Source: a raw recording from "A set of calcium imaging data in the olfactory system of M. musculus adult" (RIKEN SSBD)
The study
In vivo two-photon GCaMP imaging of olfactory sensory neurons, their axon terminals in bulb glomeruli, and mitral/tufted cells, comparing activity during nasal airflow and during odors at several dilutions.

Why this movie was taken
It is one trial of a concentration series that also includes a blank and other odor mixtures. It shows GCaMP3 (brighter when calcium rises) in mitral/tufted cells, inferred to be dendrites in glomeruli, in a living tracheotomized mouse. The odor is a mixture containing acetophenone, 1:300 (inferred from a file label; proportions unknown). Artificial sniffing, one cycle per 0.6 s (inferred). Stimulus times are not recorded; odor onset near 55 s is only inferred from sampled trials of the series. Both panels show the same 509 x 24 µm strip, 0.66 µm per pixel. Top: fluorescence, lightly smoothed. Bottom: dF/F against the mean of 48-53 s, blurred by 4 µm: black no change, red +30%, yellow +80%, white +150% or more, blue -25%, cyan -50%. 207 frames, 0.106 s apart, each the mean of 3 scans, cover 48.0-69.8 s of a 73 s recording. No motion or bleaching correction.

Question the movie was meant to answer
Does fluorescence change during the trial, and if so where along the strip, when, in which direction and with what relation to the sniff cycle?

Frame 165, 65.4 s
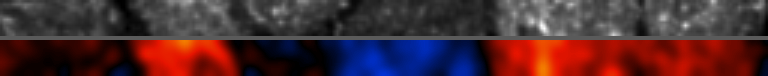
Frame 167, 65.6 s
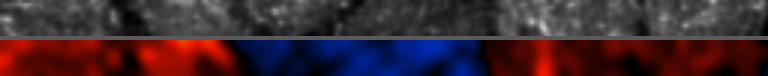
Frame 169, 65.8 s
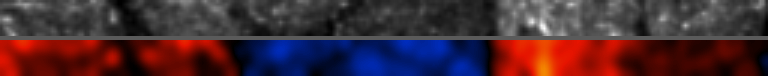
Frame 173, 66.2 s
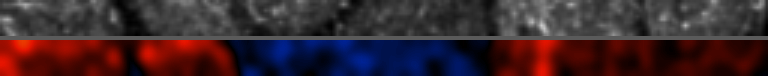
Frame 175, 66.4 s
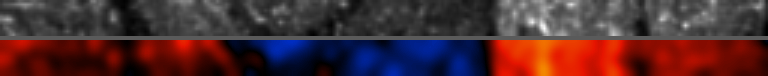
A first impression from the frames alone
Sniff timing of the fourth glomerulus stays delayed after its neighbours return to their old phases. From the notes' phase measurements: it still peaks about 0.17 s later in the 0.6 s cycle than before odor, while the punctate, first and middle glomeruli are near their old phase. Bursts of 32-38% from 65.8 to 67.7 s barely decline, and peaks are still 22-25% at 68.3 and 69.5 s. A common shift in the ventilator cannot delay only one glomerulus. Residual odor acting on its receptor, or a short-lived change in local excitability, could mix a later odor-driven input with the earlier airflow one.

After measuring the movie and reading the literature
One glomerulus keeps late sniff timing after odor
After the two strongest of four odor stimuli in one mouse, one cluster of smell-circuit fibers kept peaking later in each sniff than three of its neighbours, probably because its odor response was still fading while its normal airflow response was weakened; the cause was not tested.

Mitral and tufted cells follow the rhythm of nasal airflow even without odor, each glomerulus at its own moment in the sniff cycle. Odor changes that moment. The claim was that one glomerulus alone stays late after odor.

What decides the cause, sniff pressure, odor clearance and sensory-axon imaging, is not in these files. The delay is seen; its mechanism is untested.

In this 1:300 acetophenone-mixture trial the fourth glomerulus ends 108-119 ms later than three neighbours, all intervals clear of zero. That relative value hardly depends on the assumed sniff rate, unlike the absolute 133 ms, which ranges from 93 to 175 ms. A control oscillation without shift is measured as zero, and the delay stops at the glomerulus border.

The claim repeats only in part. The fourth glomerulus is later than all three neighbours in 2 of 4 odor movies (1:300 and 1:900) and not in the one blank. At 1:8100 it is no later than the first and punctate glomeruli; with guaiacol the punctate one lags more. Nor is it unique here: the second glomerulus stays far from its old phase, though that phase was poorly defined, and the punctate one recovers gradually. Its own response is unfinished, with fluorescence still 24-31% above baseline.

During odor all four trials already lag 99-115 ms, and late lag falls with acetophenone dilution, 133, 83 and 35 ms, with one trial per dose. A fading odor response is thus the natural starting point. But simple addition to an intact airflow response fails at the two strongest doses: the misfit reaches 1.58 and 0.71 of the old rhythm's size, against 0.17 in the blank. The lag after odor also exceeds that during odor, and at 1:900 it grows while fluorescence falls. The first reader's mixing idea therefore needs a weakened airflow component too, by adaptation or inhibition. At 1:300 the fitted airflow part even turns negative, so the two-part description is itself incomplete.

Frame averaging treats all glomeruli alike and cannot delay one. The excerpt ends before recovery. Pre-odor timing relative to the punctate glomerulus is 379-393 ms in all five trials, so no lasting reset is seen; trial order is unknown.

The likely source, Iwata et al. 2017, could not be opened. The nearest paper opened, Short and Wachowiak 2019, attributes small transients after odor to incomplete clearance. What remains new is a seconds-long, neighbour-relative delay in two trials of one mouse: a modest extension of known behaviour.

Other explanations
1. Adaptation or inhibition removes the early, airflow-locked part and leaves a later part, with no residual odor needed (about 30% as the main cause; overlaps with the preferred explanation). For: fitted airflow part is reduced; lag persists at or below baseline mean dF/F in three trials and the middle and punctate rhythms are depressed after odor. Against as sole cause: at 1:300 oscillation is 1.3-2 times pre-odor.
2. Sniff-clock or cycle-length error (under 2% for the neighbour-relative lag). Relative late lag is 111-113 ms whatever rate is assumed; absolute lag does depend on it, 93-175 ms.
3. Sensor kinetics or raised baseline moving the peak (about 5%). First and fifth glomeruli have mean dF/F +0.32 and 2-2.7 times oscillation with 23-31 ms shift. Sensor saturation not tested.
4. Light spill from the fifth glomerulus (under 2%): lag is flat across the fourth and breaks at the border.
5. Trend-fitting bias: excluded by the synthetic test (0 +/- 8 ms).
6. Motion: lateral excluded; axial untestable, unlikely to delay one glomerulus.

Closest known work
Nearest opened: PMC6597857 (Short and Wachowiak 2019; passages read). Same: artificial inhalation, two-photon, mitral/tufted cells; small transients just after odor 'likely reflect incomplete clearance of odorants'. Differs: 0.25 Hz inhalation, post-odor phase not measured in passages read. Left as new: a neighbour-relative delay of sniff phase for about 8 s after the apparent end of odor, in 2 of 4 odor trials.
Iwata et al. 2017 (Neuron; not opened, not available): likely source; same subject by title; post-odor content unknown.
PMC7378796 (passages read): sniff-locking and odor-evoked phase shift (mitral cells advance). Differs: no post-odor persistence in passages read.
PMC4672005 (passages read): mitral/tufted timing changes with concentration and adaptation. Differs: spikes during odor.
PMC4585128 (passages read): 30 s odor reduces glomerular responses for minutes, attributed to sensory-neuron adaptation. Differs: amplitude only.
PMC8691435 (passages read): superposition of air and odor responses in honey bee glomeruli. Differs: insect, no sniff phase.
PMC3610170 (passages read): sniff-linked glomerular calcium, sniffing at offset; no post-odor phase in passages read.

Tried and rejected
A ventilator shift (relative lag unchanged by assumed rate; blank); light spill; trend bias; splices and saturation; lateral motion. 'Only this glomerulus' rejected. Simple additive residual odor rejected at 1:300 and 1:900. A neighbour-relative lag in all odor trials rejected: 2 of 4. Reset lasting between trials not supported. Pooled Spearman 0.85 used overlapping windows and is replaced by within-trial values. Literature searches found no match for post-odor phase persistence, limited to titles and abstracts of open papers.

